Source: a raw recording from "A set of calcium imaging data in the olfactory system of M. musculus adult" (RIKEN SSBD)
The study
In vivo two-photon GCaMP imaging at several levels of the adult mouse olfactory system (sensory neurons, their axon terminals in glomeruli, mitral/tufted cells), comparing activity during nasal airflow and during odors at several dilutions.

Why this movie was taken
It is one recording of many in the odor series, not chosen for what it shows. A living, tracheotomized mouse has GCaMP3 (brighter when calcium rises) in mitral/tufted cells; the signal is inferred to come from their dendrites in glomeruli. Odor: amyl acetate, 1:100 inferred from the file name. Artificial sniffing, one cycle per 0.6 s (inferred). Stimulus times are not recorded; onset at about 55 s is inferred from signal timing in sampled trials of this series, offset unknown. Both panels show the same 509 x 509 µm field (1.99 µm per pixel). Left: fluorescence, gray. Right: dF/F against the mean of 48-53 s, blurred 4 µm: black no change, red +30%, yellow +80%, white +150% or more, blue -25%, cyan -50%. 88 frames, 0.429 s apart, 39.9 to 77.3 s of an 81 s recording; 3-frame running mean; no motion or bleaching correction. Single sniffs are not resolved; flicker or banding may be aliasing.

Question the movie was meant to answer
Does calcium signal in this field change around the inferred odor time, and if so where, in which direction and for how long?

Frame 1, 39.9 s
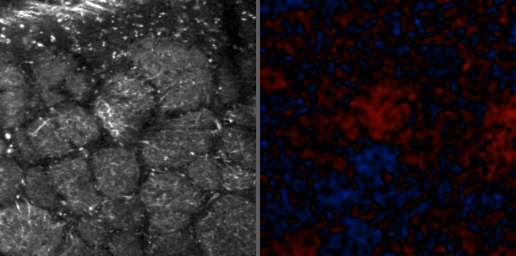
The mitral and tufted cells, the olfactory bulb's output neurons, already differ modestly in calcium from one glomerulus to another, about 15 s before the inferred odor onset. Their dendritic tufts probably fill the rounded territories, mostly about 70-150 µm across, with dark seams between them where cell bodies of periglomerular and other juxtaglomerular neurons normally sit. In the mouse, each glomerulus collects axons from sensory neurons expressing one odorant receptor; their glutamate excites the tufts, while local interneurons inhibit both tufts and axon terminals. Calcium entering through receptors and voltage-gated channels brightens GCaMP3, so the signal reports dendritic depolarization and spiking, with inhibition visible only as a fall from ongoing activity.

Artificial sniffing alone can drive sensory neurons mechanically, in about half of glomeruli in earlier rodent studies (reviewed in PMC13116878), so this is not necessarily a silent bulb. The experiment asks how amyl acetate changes that ongoing state.

Relative to the 48-53 s reference, the glomerulus with coarse, bright dendrites and a region at one margin are about 7% higher, while the adjoining round glomerulus is about 4% lower. That glomerular outline favours spontaneous or airflow-related activity over pure noise. This first frame is averaged over less time than the next ones, so one sniff phase shows more strongly. None of it can yet be called an odor response.

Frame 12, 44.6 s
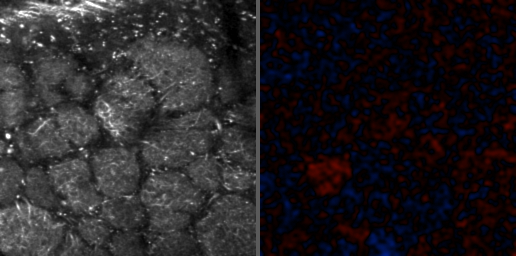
Single glomeruli are still fluctuating on their own schedules before the inferred odor, so the mitral and tufted cells' calcium baseline is restless rather than drifting. The glomerulus with coarse dendrites loses its elevation by 40.8 s, then shows small maxima at 41.2, 42.9 and 44.2 s, roughly 1.5 s apart. A strict 0.6 s sniff sampled at this frame rate would produce just that beat, so its tufts are probably driven by airflow on every sniff. Frame averaging shrinks such a rhythm, so the true swings are probably several times larger than the few percent seen.

The glomerulus on the other side of the round one behaves differently: it rises by about 7% at 42.5 s, fades by 43.3-43.8 s and rises again at 44.6 s. The rise fills much of its tuft territory and stops near the border, suggesting that many dendrites depolarize together. In slice studies, gap junctions, glutamate spillover and bursting external tufted cells synchronize the output cells of one glomerulus, and something similar may be happening here. Later odor responses must exceed or outlast these transients.

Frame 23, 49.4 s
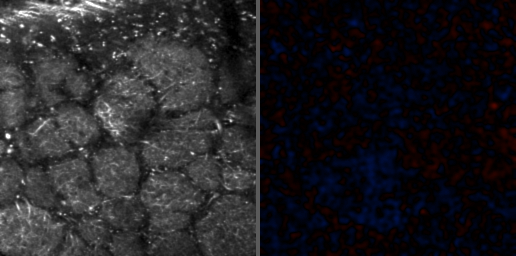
Brief calcium rises still come and go in individual glomeruli before the inferred odor, so mitral and tufted tufts are active in local groups. The glomerulus that rose at 44.6 s is back at baseline by 45.9 s and reaches about 7% again at 46.8 s. A separate small glomerulus just beyond it makes the largest baseline event so far, about 11% on average at 47.2 s, and fades within about a second. Neither follows the sniff beat clearly, which favours spontaneous bursting, though a few events cannot exclude airflow.

The coarse-dendrite glomerulus does follow it: its small maxima at 45.9, 47.2 and 48.9 s keep the roughly 1.5 s spacing that a regular 0.6 s sniff would show at this frame rate. Its 5% rise at 47.2 s is therefore better read as airflow-locked firing than as another burst. Two kinds of ongoing activity, paced and irregular, probably coexist here.

At 49.4 s the round glomerulus and some neighbours dip by about 3% together. Shared interneuron inhibition might do this, but so could one sniff phase caught across the scan, and the reference mean includes this moment.

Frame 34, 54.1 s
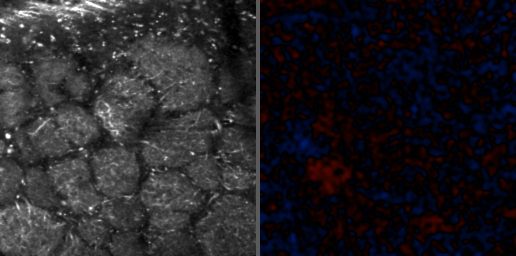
The mitral and tufted tufts keep firing in brief, glomerulus-by-glomerulus episodes, with no clear odor response about 1 s before the inferred onset. The earlier repeater beside the round glomerulus rises by about 5% at 50.2 s, is at baseline at 51.1 s and rises by about 6% at 54.1 s. That is the same size as its earlier episodes, which argues against early odor arrival.

Its neighbours follow their own timing: the round glomerulus is slightly low at 50.2 s but about 5% up at 51.5-51.9 s, while the coarse-dendrite one peaks at 50.2, 51.9 and 53.2 s. The coarse-dendrite glomerulus thus keeps the roughly 1.5 s beat expected from an aliased 0.6 s sniff, so airflow probably paces it. The repeater's uneven intervals fit spontaneous bursting better. Differences in timing do not by themselves exclude airflow, because glomeruli can prefer different sniff phases.

At 54.1 s part of an adjacent glomerulus dips by about 3% as the repeater rises, and through this baseline the two have tended to move in opposite directions. Lateral inhibition through interneurons could do this, but opposite sniff phases could too, and the round neighbour shows no matching dip.

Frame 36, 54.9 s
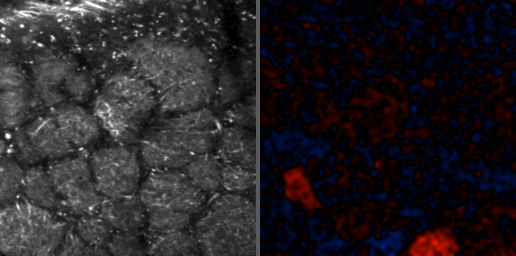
Two glomeruli now switch on together at the inferred odor time, probably the first amyl acetate response. Between 54.5 and 54.9 s, calcium rises across the tufts of a small glomerulus beside the earlier repeater, by about 12%, and of a larger one at the field margin, by about 19%, roughly 300 µm away. Both exceed the earlier transients, and both had been nearly flat beforehand. Most glomeruli between them stay near baseline, as expected if sensory axons carrying only certain receptors release glutamate there. Averaging over three frames can advance and soften the apparent onset, so the true rise may be later and steeper.

The repeater fades as they rise, so its 54.1 s activity was probably another spontaneous episode. A glomerulus beside the marginal one dips by about 5%, but already at 54.5 s; inhibition driven by the newly active tufts therefore cannot easily explain its start. The small leader is not the small glomerulus that fired at 46.3-47.2 s, which lies elsewhere and stays near baseline. Its quiet history makes a chance burst unlikely, but persistence must confirm that the odor drives it.

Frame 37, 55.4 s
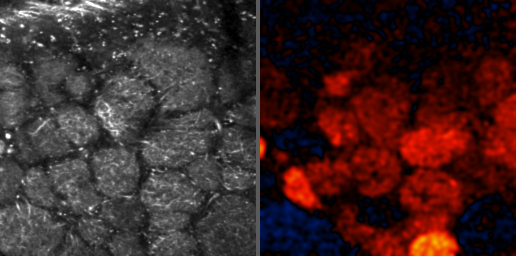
The bulb's output neurons now respond to what is very probably amyl acetate, with calcium rising in many glomeruli within about one frame interval. The two early glomeruli strengthen instead of fading, the small one to about 30% and the marginal one to about 50%, supporting an odor response. Later-recruited glomeruli mostly reach only 10-25%, with sharp differences between neighbours. Such breadth fits a strong odor engaging many receptor types; the leaders' sensory neurons are probably more sensitive or faster. Weak, diffuse rises may include out-of-focus light.

One large glomerulus instead falls about 5% below baseline across much of its territory; a second large one falls only slightly, and a smaller one barely changes. Periglomerular and short-axon cells may be inhibiting tufts or sensory terminals. Reduced glutamate input is at least as likely: in glutamate and calcium imaging of the same glomeruli, suppressed mitral/tufted calcium was nearly always accompanied by suppressed glutamate (PMC8059884). Opposite changes ending at glomerular borders argue against a simple brightness shift. The neighbour that dipped at 54.9 s now rises, so its dip was not lasting suppression.

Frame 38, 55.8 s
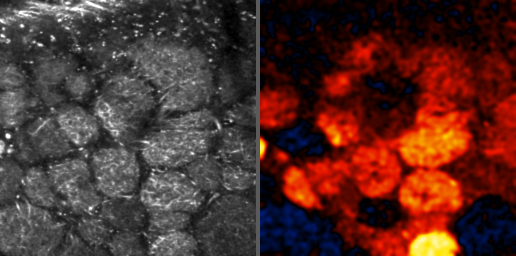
The odor response of the mitral and tufted cells is now diverging, with some glomeruli strengthening much faster than others. Two adjacent glomeruli in the field's interior climb from about 15-25% to 40-50%, and the marginal leader doubles to about 100%. The small early leader rises only from about 32% to 42%, so an early start does not predict the largest response. Continued input over successive sniffs probably lets calcium accumulate, and GCaMP3's slow decay helps.

The coarse-dendrite glomerulus lags: its rise of about 12% at 55.4 s slips to about 5%, with part of its territory near baseline. Before the odor this glomerulus already rose and fell with the aliased sniff, so the dip is most simply one sniff phase in a weakly excited glomerulus. In two repeat trials it also alternates from frame to frame at this stage, at different moments. Brief periglomerular or short-axon inhibition remains possible.

One large suppressed glomerulus stays about 5% below baseline and the other reaches about 3% below, so suppression outlasts the first moments of the response. The glomerulus beside the compartmented one stays slightly low, as it was before onset, rather than joining the excitation.

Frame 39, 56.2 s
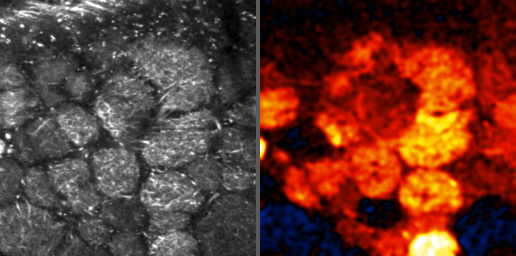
A second, later wave of excitation is now recruiting mitral and tufted tufts. The large glomerulus beyond the strong interior pair rises from about 15-20% to 40-45% across its territory, having lagged the leaders by roughly 0.5-0.8 s, about one sniff. One at the opposite margin rises equally late, to about 50%. Slower or less sensitive receptor neurons, or release from early inhibition, could delay them. The narrow dendritic band between the large glomerulus and the nearer interior one climbs fast, from about 35% to 70%, overtaking that glomerulus; it is probably a separate glomerulus with its own input. The marginal leader reaches about 130%, while the small early leader weakens slightly.

The coarse-dendrite glomerulus recovers to about 18%, so its fall was brief, fitting sniff-phase activity or transient inhibition. The quiet glomerulus beside the compartmented one also returns to baseline, though spreading out-of-focus light could contribute to both. The large suppressed glomeruli stay about 3-4% low, so their inhibition, or loss of input, is more sustained.

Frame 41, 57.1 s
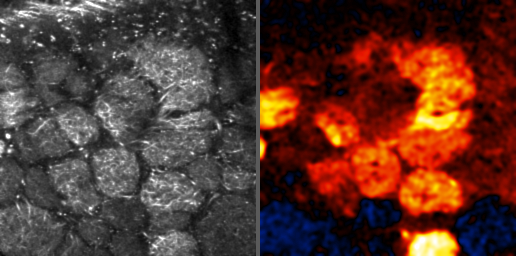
The bulb's response is becoming sparser: many weakly driven mitral and tufted tufts fall quiet while the strongest outputs persist. The small early leader drops from about 34% to 3%, mostly by 56.7 s, and a small glomerulus near the coarse-dendrite one falls from about 30% to 3%. Their collapse within two frames shows how fast GCaMP3 can fall here, so their firing probably almost stopped.

The nearer interior glomerulus almost halves, from about 60% to 35%, yet the narrow band beside it stays near 80%, supporting separate inputs. The large late glomerulus and one at the opposite margin have climbed and now level off near 45-55% and 70%, so odor has probably not ended.

The previously unresponsive small glomerulus beside the round one now falls about 4% below baseline, and the two large suppressed ones stay low. Growing periglomerular and short-axon inhibition could do this, though reduced input, adaptation or sniff-phase aliasing may contribute. Tufts beside the marginal leader also collapse, from about 25-30% to near baseline, while it stays above 120%, so its scattered light cannot explain their earlier rise. Two repeat trials show the same dropouts, making them part of the odor response rather than chance endings.

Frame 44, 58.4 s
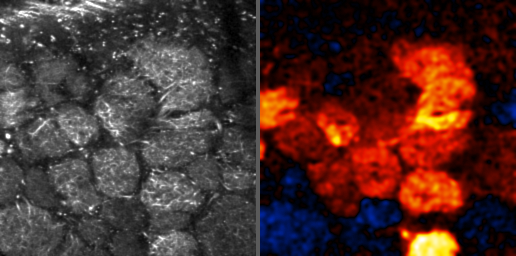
Mitral and tufted output is settling into a declining plateau rather than switching off, so the odor is probably still present. The glomerulus at the opposite margin slips from about 70% to 50%. The round glomerulus falls from about 40% to 25%, and the marginal leader begins a slow decline from about 120% to 110%. Glomeruli that dropped out earlier lost most of their signal within a second, so these slower ones are likely still firing. Receptor-neuron adaptation, terminal depression or building inhibition could cause the unequal fading.

Suppression is also diverging: one large suppressed glomerulus drifts patchily back toward baseline, while the other and the small one beside the round glomerulus deepen to about 7-8% below. That favours glomerulus-specific inhibition or input loss over one shared shift. The quiet glomerulus beside the compartmented small one has risen to about 15% by 58.0 s, perhaps through slow recruitment or weak rebound; the same late rise occurs in two repeat trials, so it belongs to the odor response.

Within that small compartmented glomerulus, an edge strip keeps a spot near 75-80% while the rest is about 35-40%, suggesting a strongly active dendrite or juxtaglomerular cell rather than uniform tuft activity.

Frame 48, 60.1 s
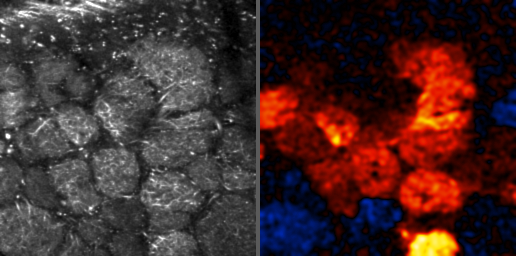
Odor-driven mitral and tufted output keeps sagging slowly in most active glomeruli, with no sharp end to the response. The narrow interior band falls from about 64% to 46%, and the late large glomerulus and the one at the opposite margin each lose about 30%. The marginal leader fades too, from about 108% to 90%. Losing a sixth to a third in 1.7 s is far slower than the collapse of the early dropouts, so input likely continues but weakens. In a 30 s odor test in mouse, declining glomerular output came mostly from receptor-neuron adaptation in the nose rather than tired synapses (PMC4585128); inhibition may add to it. Unequal rates make bleaching common to all glomeruli a poor explanation.

One large suppressed glomerulus and the small one beside the round glomerulus stay about 7-9% low, so their suppression does not weaken in step with the excitation. The coarse-dendrite glomerulus stays only weakly raised, by about 5-10%.

The bright spot in the compartmented glomerulus persists, supporting a distinct active dendrite or cell. A thin strand between the band and the round glomerulus also stays elevated, probably a dendrite of an active output neuron.

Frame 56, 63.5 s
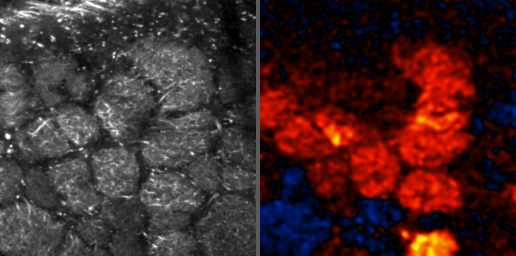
Two weakly driven glomeruli follow their own schedules above the fading odor response, so their mitral and tufted tufts are not simply following a steady odor input. The pre-odor repeater beside the round glomerulus climbs from about 18% to 25% at 61.8-62.3 s, then drops to about 16% by 63.1 s. This small swing resembles its pre-odor episodes and suggests that local bursting persists during odor. The quiet glomerulus beside the compartmented one instead keeps gaining, wavering between about 15% and 22% and ending near 20%, while most of its neighbours lose signal. Slow recruitment, or gradual release from inhibition as neighbouring drive wanes, would fit; two repeat trials show the same upward trend, so it is not a chance burst.

The marginal leader continues its steady decline, from about 90% to 60%. Adaptation or inhibition is reaching it too, without a sharp odor-off signal. The large suppressed glomerulus and the small one near the round glomerulus both stay about 6-7% below baseline, so neither is yet released. The round glomerulus itself has levelled off near 20%, which shows that fading has slowed unevenly.

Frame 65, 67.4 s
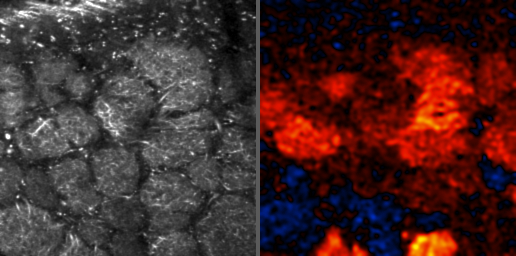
The bulb's output switches abruptly after seconds of slow fading, probably because the odor has just ended, about 12 s after its inferred onset. Between 66.6 and 67.4 s, the round glomerulus falls from about 17% to 4%, and the other interior one beside it from about 20% to 9%. The compartmented glomerulus loses about half of its bright spot, so that cell or dendrite had depended on the same drive.

Other tufts switch on together: a marginal glomerulus jumps from about 10% to 34%, already moving at 67.0 s, the formerly quiet one reaches about 30%, and a small glomerulus and another at the margin rise to about 20-25%. Dendrites stay in place, arguing against movement. Two repeat trials show the same switch in the same glomeruli within about a frame, so it is locked to the stimulus. Bulb interneurons give isoamyl acetate off-responses that track odor offset, probably generated within the glomerular network (PMC3578271). Release from inhibition could do likewise here, though a valve-related airflow change cannot be excluded.

The marginal leader and narrow band remain high, so lingering odor or continued local firing probably sustains them. The large and small suppressed glomeruli are still about 4-6% low, so not all inhibition lifts at once. Frame averaging hides the switch's true speed.

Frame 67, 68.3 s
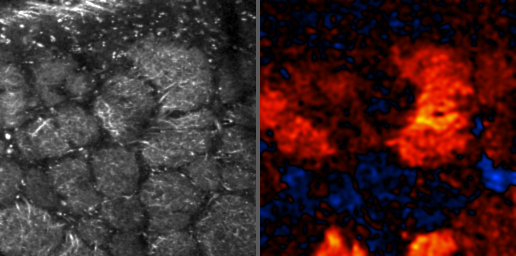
The bulb's output neurons are splitting further after the probable odor offset, so this is not a uniform return to baseline. The strongest off-response, in a marginal glomerulus, peaks near 48% at 67.8 s and still holds about 40%. Others are briefer: the small glomerulus loses about a third, another marginal one about half, mostly after 67.8 s, and the formerly quiet one falls from about 30% to 21%. Such brief peaks fit short bursts released by odor removal.

The round glomerulus now sinks about 4% below baseline, and the interior one beside it returns to near zero. Lost odor drive would explain a return to baseline; the undershoot suggests added inhibition or after-depression of ongoing input.

The large glomerulus that stayed suppressed and the small one below the round glomerulus both return to about baseline, while the other large one rises to about 10%, probably through release from inhibition or returning input, with weak rebound. A small marginal glomerulus that had fallen only slightly low now drops to about 14% below.

The narrow band brightens from about 38% to 44%, which indicator decay cannot produce. It does so in two repeat trials as well, so this is an offset-linked rebound rather than chance bursting. The nearer interior glomerulus dips to about 15% and recovers.

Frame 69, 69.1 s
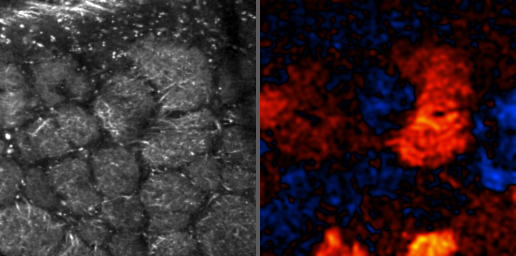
Odor-driven output is now draining from several glomeruli, but unevenly, as their mitral and tufted cells lose input or come under inhibition. The large late glomerulus drops by about a third, from about 22-31% to 14-21%, faster than its earlier sag and compatible with falling drive plus GCaMP3's decay. The narrow band loses about a quarter, so its rise at 68.3 s was brief, while the nearer interior glomerulus barely changes.

The formerly quiet glomerulus, which switched on at 67.4 s, falls from about 21% to 8%, supporting a short off-response. The strongest marginal off-responder fades more slowly, to about 32%. The coarse-dendrite glomerulus and a marginal one beside the small suppressed glomerulus sink below baseline, mostly by 68.7 s. The coarse-dendrite dip is only about 4%, but it recurs at this stage in two repeat trials, so a chance pause is unlikely; periglomerular or short-axon inhibition after the odor, or a brief loss of airflow-driven input, could do this.

The marginal leader instead brightens, from about 42% to 54%. These opposite trends argue against a common brightness shift; residual odor or local bursting probably sustains the leader.

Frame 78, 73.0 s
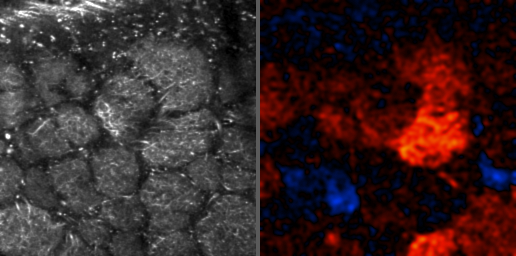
The bulb's output is relaxing slowly, with some inhibition lifting while most excitation drains. The marginal leader fades from about 54% to 29%, the marginal off-responder shrinks from about 32% to 10%, and the large late glomerulus changes little. The nearer interior glomerulus does the opposite: it climbs from about 24% to around 30%, above its late-odor level of about 20-25%. Indicator decay cannot produce a rise, so its mitral and tufted tufts are firing more after the probable offset, through release from inhibition or sustained local excitation. Two repeat trials show the same late climb, so it belongs to the response. Residual odor alone should wane, not strengthen it.

The coarse-dendrite glomerulus returns to baseline by 70.0 s and becomes weakly positive by 73.0 s, so its dip was brief. The round glomerulus is back near baseline by about 69.6-70 s. Beside it, the lower part of the former repeater's territory, facing the round glomerulus and perhaps a separate glomerulus, sinks to about 13% below by 71.3 s and stays there. Uneven periglomerular inhibition or lost baseline input could explain this. The small marginal glomerulus also stays about 11% low, so recovery remains local rather than bulb-wide.

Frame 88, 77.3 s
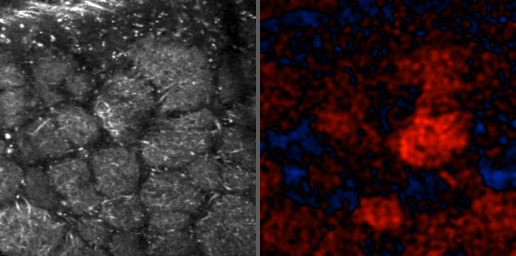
The bulb's output is still winding down locally, with one persistent glomerulus outlasting the rest. The nearer interior glomerulus's mitral and tufted tufts hold near 30% until 76.4 s, well above all others, then read 26% and 18% in the last two frames. The marginal leader meanwhile fades steadily from about 29% to 8%, so loss of drive is not synchronous.

In those last frames a small glomerulus next to the round one also rises, from about 5% to 17%, and the suppressed patch beside the round glomerulus nearly recovers. The final frame is averaged over less time than the others, so a single sniff phase shows more strongly, and two repeat trials do not share a matched fall and rise. These end changes are therefore weak evidence; airflow-locked or spontaneous firing could produce them. The small glomerulus had already been about 5-8% above baseline, a modest release after its suppression during odor.

The small marginal glomerulus stays about 9% low, and the small early leader still lies about 4% below baseline. Some excitation and suppression thus last over 20 s after the inferred onset, but without recorded odor timing, aftereffects cannot be separated from lingering odor.

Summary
Receptor-specific sensory axons excite mitral and tufted dendrites within each glomerulus, while interneurons can restrain them. This wiring is known from other work; the movie shows only the resulting calcium. From 39.9 to 54.1 s, single glomeruli changed by about 5-11%: the coarse-dendrite one with a 1.5 s beat, as expected from an aliased 0.6 s sniff, others irregularly. At 54.5-54.9 s two separated glomeruli switched on, and by 55.4 s many had joined. Later recruits peaked around 56-57 s, the marginal leader near 130%, while one large glomerulus and a small one fell 5-9% below baseline and a second large one dipped briefly. By 57.1 s weak responders had dropped out. The strong ones then sagged slowly, probably through receptor adaptation or inhibition. At 66.6-67.4 s the pattern reorganized: the round glomerulus lost its excitation, a formerly quiet one reached about 30%, and a marginal one soon reached 48%, probably reflecting odor offset. Afterward the nearer interior glomerulus climbed again to about 30%, while a small marginal one became suppressed. By 77.3 s the marginal leader was near 8%.

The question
Yes. Calcium changes sharply at the inferred odor time, in both directions and glomerulus by glomerulus. Excitation begins at 54.9 s, spreads at 55.4 s and is well developed at 57.1 s; suppression is clear from 55.4-57 s. Excitation lasts from about 2 s in the small early leader to over 20 s in the interior glomerulus. Suppression in the large glomerulus and the small one beside the round glomerulus lasts about 10-12 s and ends near the probable offset; the early leader stays about 4% low to the end. Two repeat trials in the same field reproduce onset, dropouts and offset within about a frame, so this is very probably an odor response. How long is only partly answered: stimulus times are unrecorded, the recording ends before full recovery, and without an air control airflow effects of the odor valve cannot be excluded.

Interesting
1. Adjacent glomeruli had opposite schedules: the compartmented one peaked by about 57 s and faded, while its quiet neighbour grew slowly from about 8% to 20% and peaked near 30% at 67.4-67.8 s. The neighbour may give an off-response, through release from inhibition or receptor-neuron rebound. Fairly sure of the pattern, which repeats in two other trials; unsure of the cause. Vary odor duration with recorded valve timing, and image the sensory terminals in the same glomeruli.

2. The small early leader was among the first to fire, yet was quiet by 57.1 s and then stayed about 4% below baseline. Fast, sensitive input may be cut off by interneurons recruited later, or may adapt. Sure of the sequence, unsure of the cause. Image several dilutions, with local GABA-receptor blockade and glutamate imaging.

3. The odor left opposite aftereffects. The nearer interior glomerulus rose from about 20-25% late in the odor to about 30% several seconds after the probable offset, while a small marginal glomerulus went from about +15% early in the odor to about -15% near 69 s. Both recur in two repeat trials. Release from inhibition could explain the first and after-inhibition or loss of input the second. Moderately sure. Test whether each tracks odor offset when duration changes, with sniff-synchronized imaging and an air-only control.

